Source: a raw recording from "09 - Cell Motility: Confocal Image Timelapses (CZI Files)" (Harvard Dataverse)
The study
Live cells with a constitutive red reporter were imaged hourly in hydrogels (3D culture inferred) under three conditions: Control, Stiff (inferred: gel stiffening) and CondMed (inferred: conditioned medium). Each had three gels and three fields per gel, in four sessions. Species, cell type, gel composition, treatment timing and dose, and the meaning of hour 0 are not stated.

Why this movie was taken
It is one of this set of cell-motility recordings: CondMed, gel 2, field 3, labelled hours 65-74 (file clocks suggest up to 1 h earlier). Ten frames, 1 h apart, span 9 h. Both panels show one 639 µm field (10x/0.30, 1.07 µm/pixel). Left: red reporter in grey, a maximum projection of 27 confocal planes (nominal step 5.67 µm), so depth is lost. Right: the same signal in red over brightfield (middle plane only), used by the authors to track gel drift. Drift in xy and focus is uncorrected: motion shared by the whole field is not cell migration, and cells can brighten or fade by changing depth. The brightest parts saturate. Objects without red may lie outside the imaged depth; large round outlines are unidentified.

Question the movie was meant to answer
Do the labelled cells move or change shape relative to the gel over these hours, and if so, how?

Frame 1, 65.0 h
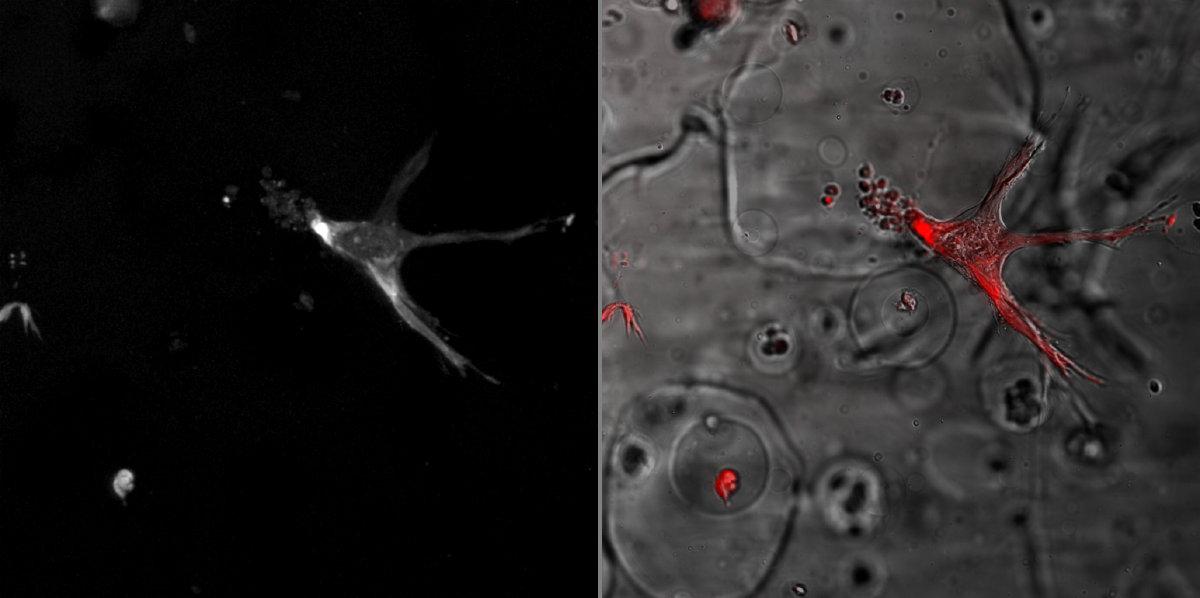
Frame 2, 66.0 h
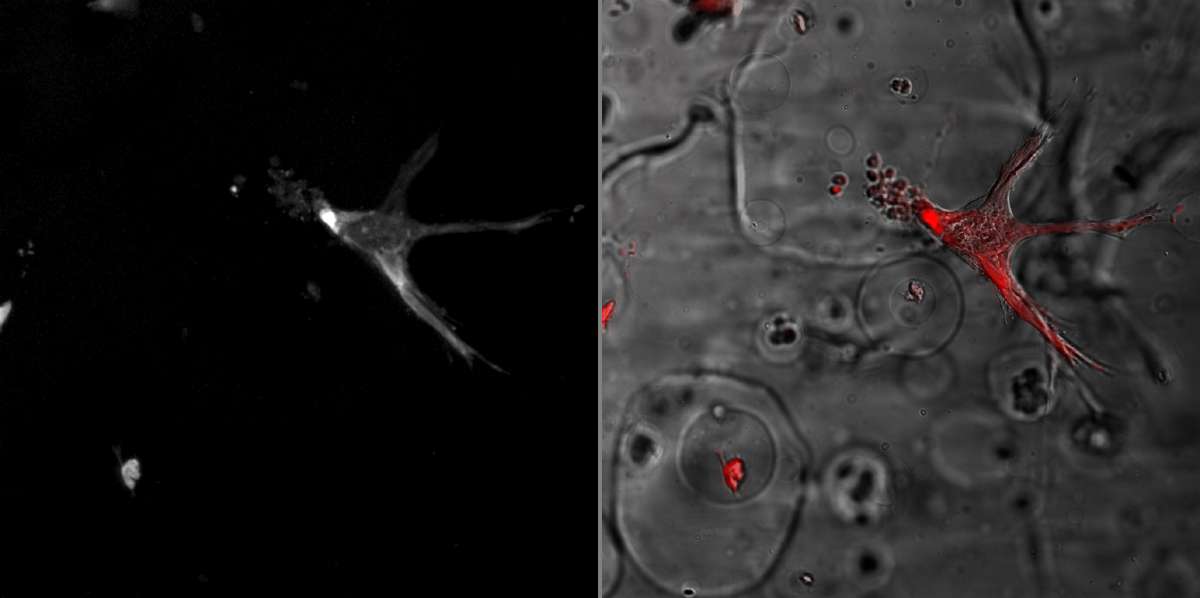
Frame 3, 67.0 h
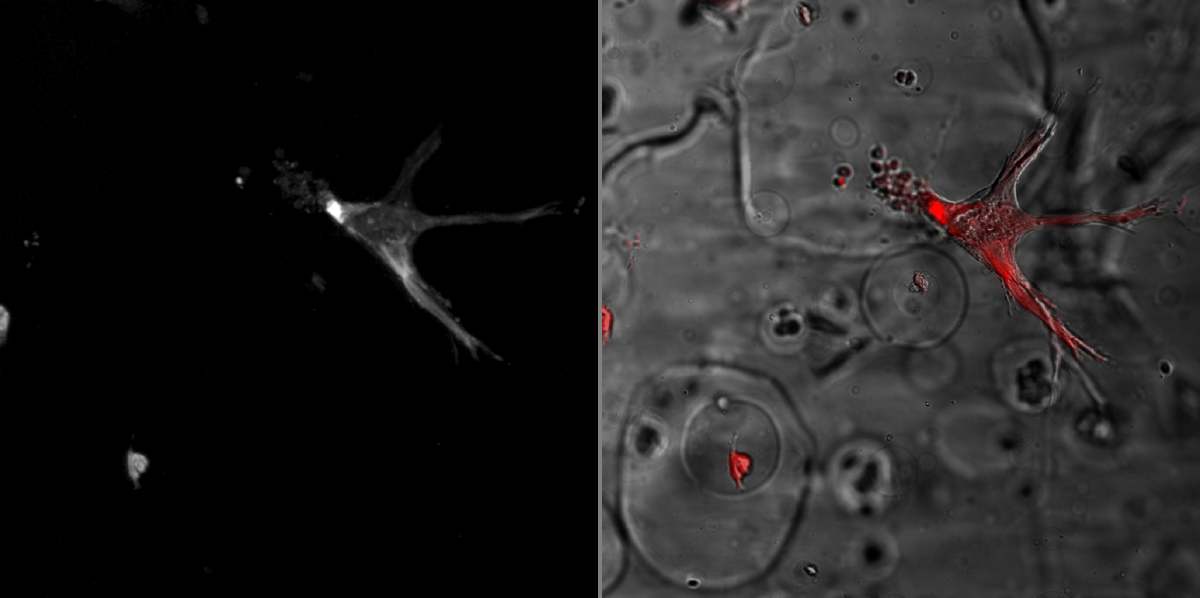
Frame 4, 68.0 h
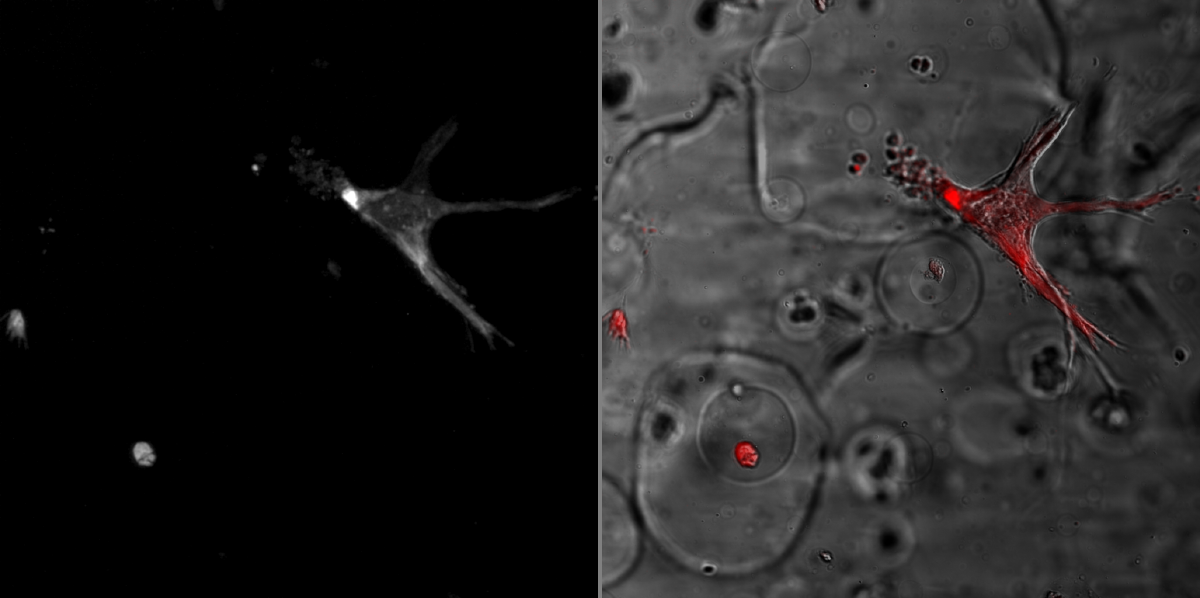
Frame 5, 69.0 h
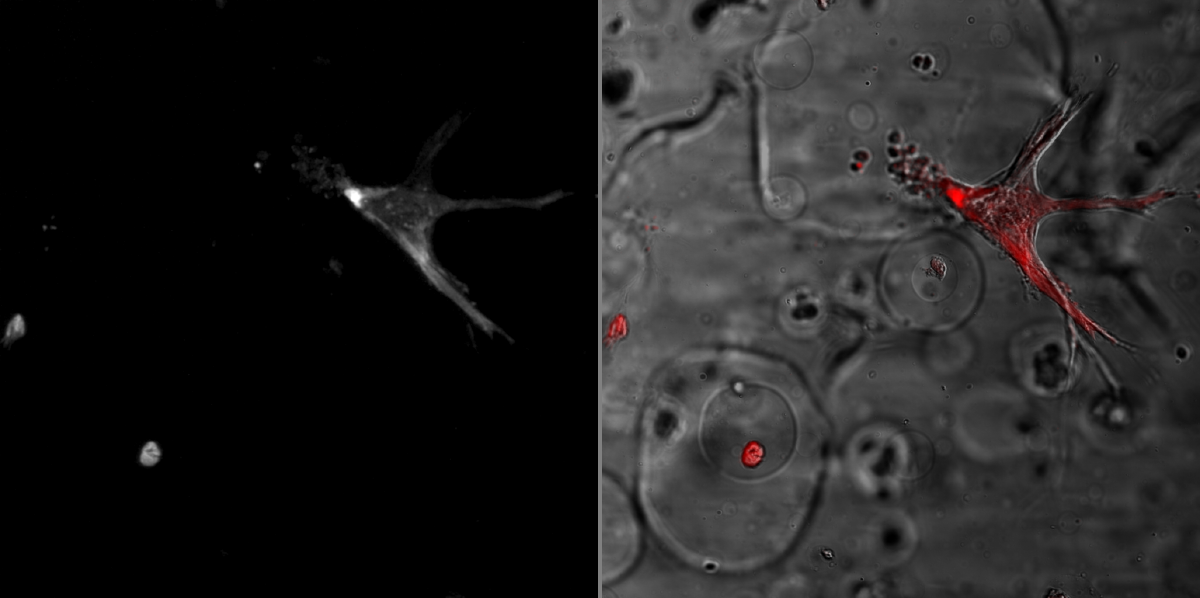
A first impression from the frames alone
A dark, spindle-like, apparently unlabelled cell moves and re-branches along the outside of the round outlines. Seen: a dark, out-of-focus elongated body changes every hour, while a small particle on the nearby outline and the outline itself keep their relative positions. It crosses the outline's lower edge at 65 h and is a thin streak at 66 h. At 67-69 h it has two limbs meeting near the outline, one pointing toward the dark clump. By 70 h that limb is gone and a long curved limb reaches toward the larger outline, persisting at 71-72 h. The thickest part lies near the smaller outline at 70 h, midway along the curved limb at 73 h, and nearer the outline again at 74 h. Known: migrating mesenchymal cells often select between competing protrusions and move the cell body along the one that holds. Inference: this is probably a live cell, or processes of two cells, following the surfaces of the round structures. It may be the most mobile object in the central gel, yet reporter-based tracking would miss it. It could lack reporter, or lie outside the confocal stack.

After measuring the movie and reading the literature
A dark cell rearranges outside the red channel
In one movie, a blurred, dark, branched body that never shows up in red changes shape and place every hour among round structures; it is most likely an ordinary live cell that the red recording misses, but its depth was never measured.

First, what could not be tested. There is one brightfield plane and a maximum projection of red, so depth, reporter status, cell number and contact with the outlines are unknown. The count is one body in one movie.

Within that limit, the movement is real. After removing 40-45 px of drift, on which three large neighbours agree, windows here include the lowest hour-to-hour correlation of 536 (0.72; field median 0.97). At 65 h a dark body crosses the lower edge of the small outline. By 66 h a limb reaches toward the lobed clump. At 67-69 h that limb and a lower one converge near a small particle, with faint striations between. At 70 h the upper limb is gone; darkness lies by the small outline and along the large one until 72 h. At 73 h one body about 125 um long remains, and at 74 h a compact wedge.

Could focus or projection produce it? Removing any smooth change over time leaves this site with the largest residual of 552 windows (7.4; median 1.62), and static bands and neighbours low. That speaks against slow focus drift. Counting against my reading, a wider group of blurred bands at the right of the same field has a similar box-mean residual (4.7 v 4.5) and also shifts or fades. They may be other cells, or focus effects. Single-plane projection could also merge two cells into one 're-branching' cell. I put a live cell or cells at 0.85.

No red follows the body. A first comparison hinted at excess red in four frames; a shifted-mask null removed it in all ten. This does not show a missing reporter. In one other conditioned-medium movie, two shape-changing objects with little or no early red gained red late, although haze rose too. They show that early absence can mislead; they do not test this cell. None of the other four movies showed an inspected equivalent: the top sites were labelled in three, and faint shade in the stiff gel.

The first reader's 'outside the outlines' fails at 65 h, where the two overlap in projection. 'Selecting between protrusions' is untested at hourly sampling.

The record reports nothing on this and no source paper was found. The nearest work opened, fibroblasts elongating and translocating in PEG gels, covers the behaviour; arm competition, interface guidance and unlabelled-cell tracking are also published. What remains is one more example, and a caution for red-only tracking of this field.

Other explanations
Test needed first and not possible here: a brightfield z-series or the full stack (only one brightfield plane and a maximum projection exist).

1. Two cells, or processes of two, overlapping in projection (about 0.35 within the live-cell reading). For: separate limbs at 67-69 h; detached lower segment at 71-72 h. Against: limbs converge with striations between; one continuous body at 73 h. Not resolved.

2. Focus change revealing static objects, or refraction at outline edges (about 0.09). For: focus drifts (sharpness 2.67 to 2.29); other blurred bands change too; the lower segment abuts the large outline's own rim. Against: highest non-smooth residual, and static neighbours unchanged. A smooth fit does not exclude an abrupt focus step, but such a step should also have disturbed the neighbours.

3. Gel folds pulled by an unseen cell (about 0.06). For: paired dark/bright edges, striations. Against: compact wedge at f10; nearby gel stable at 0.98-0.99. It still implies a live cell.

4. Registration error: rejected, as several fixed features agree.

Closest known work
Nearest: PMC3857815 (opened, passages). Dermal fibroblasts and HT-1080 cells in degradable PEG gels; fibroblasts move by elongation, attachment, body translocation and rear release; tracked in minimum-intensity z-projections with a non-cellular feature subtracted. Same: elongated cells rearranging in a gel, with drift correction. Differs: identified cells, full stacks, 15-min sampling. Left as new: only that one more such body occurs in this dataset without matching red.

PMC12757058 (opened, passages): macrophages and HUVECs on hexagonal patterns, with seesaw competition between arms. Same: one arm lost as another grows. Differs: 2D, resolved actin, many cells; competition is not tested here.

PMC10980809 (opened, passages): cells use domain interfaces in bicontinuous gels as paths. Same: possible boundary following. Differs: interfaces known; here outlines unidentified and contact unproven.

PMC9872392 (opened, passages): transmitted-light tracking of unlabelled and out-of-focus cells in 3D chambers. Same: brightfield recovers cells without fluorescence. Differs: a method at 4x.

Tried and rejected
Automatic tracking of the small particle (failed; viewed instead). Whole-body threshold segmentation (also picks static shade; fixed-site grey levels used instead). Ring comparison of red (suggested excess in 4 frames; removed by a shifted-mask null). Red-haze shadows as a depth clue (not interpretable in a maximum projection). 'Most mobile object' as a claim: narrowed to most-changing window by correlation, since other bands change too and field margins were excluded. No speed is given, because identity between frames is uncertain.

